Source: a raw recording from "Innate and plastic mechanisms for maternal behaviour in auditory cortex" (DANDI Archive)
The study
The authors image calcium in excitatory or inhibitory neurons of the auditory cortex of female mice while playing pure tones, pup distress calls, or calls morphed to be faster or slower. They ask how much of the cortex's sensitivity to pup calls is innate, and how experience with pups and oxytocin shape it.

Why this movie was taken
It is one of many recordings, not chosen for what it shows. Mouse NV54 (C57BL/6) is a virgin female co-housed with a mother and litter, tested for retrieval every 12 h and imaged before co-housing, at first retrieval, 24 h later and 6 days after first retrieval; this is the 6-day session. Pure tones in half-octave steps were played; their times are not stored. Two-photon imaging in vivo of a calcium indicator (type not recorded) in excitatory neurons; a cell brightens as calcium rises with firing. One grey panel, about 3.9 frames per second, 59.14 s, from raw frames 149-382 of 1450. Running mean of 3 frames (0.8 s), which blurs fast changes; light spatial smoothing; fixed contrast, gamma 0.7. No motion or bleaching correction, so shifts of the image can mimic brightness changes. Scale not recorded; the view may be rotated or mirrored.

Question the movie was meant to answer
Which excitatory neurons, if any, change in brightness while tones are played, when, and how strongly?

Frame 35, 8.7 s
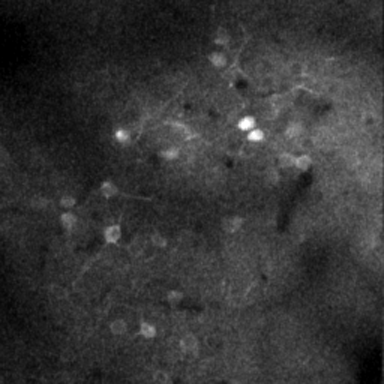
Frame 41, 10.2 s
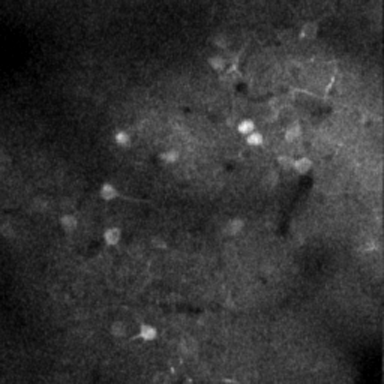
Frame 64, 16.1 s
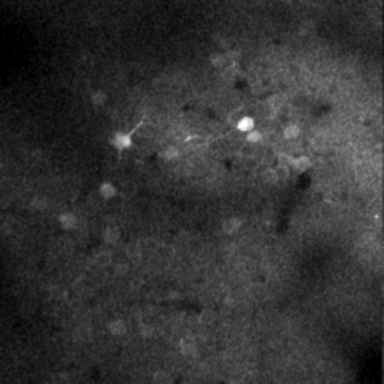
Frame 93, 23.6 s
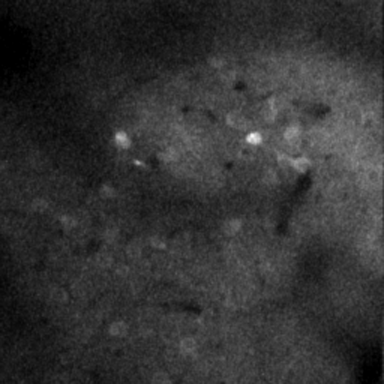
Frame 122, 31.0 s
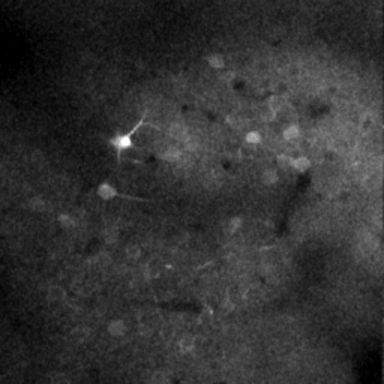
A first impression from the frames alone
One neurite flares at least four times, and the notes count it as separate objects. Frames: a short, bright segment lies at nearly the same place relative to the gaps and somata at about 7.2-8.7 s, 15.1-16.1 s, 26.9-28.7 s and 55.3-55.6 s, with a remnant at 56.8 s. The notes call it a bundle, a flare and a bright neurite in different places. Three of the flares fall close to firing of the saturated cell's partner (about 8, 16 and 55 s). At 16.1 s a fine line runs from near the segment toward that partner. Timing: the segment is bright at 7.2 s and 15.1 s, before the partner reaches its peak, and it flares near 27-28 s while the partner is fading. Inference: it may be a dendrite of the partner, or of an unseen cell with shared input, whose calcium sometimes leads the soma or occurs without it. Background knowledge: dendrites can generate local calcium events, but most dendritic signals follow somatic spikes, so a leading dendrite would be notable.

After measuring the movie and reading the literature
A neurite flares while passing a bright cell
A short bright streak in a mouse's auditory cortex lit up four times together with a stub at the edge of a bright cell, without following that cell or its neighbour, so it most likely belongs to a nerve cell whose body is out of view, though this could not be traced.

What could not be tested comes first: there is no depth stack, no sound timing and no unaveraged recording, so the neurite's parent and any true lead are inferred.

The streak between the process-bearing cell and the touching pair is real. It exceeds five robust SD four times, peaking at 7.7, 15.1, 27.7 and 55.6 s, and stays within one pixel. The first reader was right that the different notes describe one object. Averaging over three moving frames probably made it look doubled near 7.5 s. Focus or drift does not explain all four flares, though the fourth came at a sharp moment (97th percentile).

Its partner in activity is a stub at the left edge of the saturated cell, which flares in 4 of 4 events (r 0.88). A stretch beyond that soma correlates too (r 0.61), but is clear in only 2 of 4 single events, and the bridge between segment and stub (r 0.51) appears only in averages. One arc about 100 px long is thus a reasonable reading of the maps, not a traced fibre.

Ownership by the partner cell is unlikely. The segment leads it in two events, flares alone in one and follows in one; the partner's 24 s event gives no flare. Against my reading, 3 of 4 flares lie within 1.2 s of a partner onset, p 0.02 before correcting for four cells tested; an earlier correlation test gave 0.075. An unseen cell sharing input with the partner, the first reader's second option, remains open and is compatible with the explanation I prefer.

Ownership by the saturated cell is the stronger rival. It is favoured by contact with the stub and by the stub rising before the segment in 4 of 4 events, by at most about a frame. It is opposed by 3 of 3 clean somatic rises without a flare and by a bright stub beside a dim soma at 55 s. I give about 0.65 to a neurite of an out-of-view neuron, 0.18 to the saturated cell, 0.09 to the partner.

If a process does cross this soma, a soma ROI would pick up some of its signal; gains along the presumed crossing are clear in only 2 of 4 events. Such contamination is already in print (PMC8815790), and overlapping dendrites are a stated problem for dendritic imaging (PMC6974354). What remains is one more example.

The same neurite was not found in 2 of 2 other sessions of this mouse, at different planes. The source paper could not be opened.

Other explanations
(a) Dendrite of the saturated cell with local events, 0.18. For: the stub meets its edge; the stub leads slightly in 4 of 4. Against: 3 of 3 clean somatic rises without a flare; at 55 s the soma is dim beside a bright stub; stub vs soma r 0.03. The rise near 57 s falls in the flare's decay and is not counted. Early somatic values are clipped.
(b) Dendrite of the partner, sometimes leading it, 0.09. For: 3 of 4 flares near partner onsets, p 0.02 uncorrected. Against: the segment leads in 2, lags in 1 and flares alone in 1 of 4; the 24 s partner event has no flare; the co-flaring stub lies at the other soma.
(c) Branch of the process-bearing cell, 0.04: matches in 1 of 4 flares; its 33 and 51 s bursts leave the segment dark.
(d) Focus, drift or noise, 0.04. Correlation with shift 0.12, shift speed -0.16, static-texture sharpness 0.26, template similarity 0.16. Sharpness at the flare peaks sits at the 41st, 45th, 66th and 97th percentile, so focus may boost the fourth flare but does not explain all four.

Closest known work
Nearest opened: PMC8815790 (passages). Its Figure 1 shows a false transient in a neuron's trace coming from a dendrite, and it corrects such mixing. Same: a process next to or over a soma adds signal. Differs: other data; a method paper. Left as new: only this single example.
PMC6974354 (passages): high somato-dendritic coupling in V1 layer 5; names overlapping dendrites and movement as problems for local dendritic signals. Differs: traced cells with a motion marker.
PMC9233502 (passages): auditory-cortex tuft and basal dendrites traced with z-stacks, anaesthetised mice. Differs: identified dendrites, fear learning.
PMC6664352 (not opened; abstract): review on interpreting somatic, axonal and dendritic calcium.

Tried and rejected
Rejected: separate processes at each flare; motion as the common cause; the process-bearing cell as parent. Disfavoured, not excluded: partner and saturated cell. Not found: the same neurite in two other sessions. Withdrawn after checking: the 57 s somatic rise as a non-response, and a general contamination claim. Signal along a presumed crossing of the soma exceeds the upper soma in 4 of 4 events, but in the first it falls (-298), in the second it is near zero (+31), and in the second the lower soma rises more (+594); only the third and fourth show a clear gain (+723, +888).
Processing: the 3-frame mean doubles moving structures and blurs lags; gamma and clipping affect bright somata, not the segment; the 59 s excerpt limits the count to four. A single optical plane can make one process look like separate pieces. None of these would create four fixed-place flares.

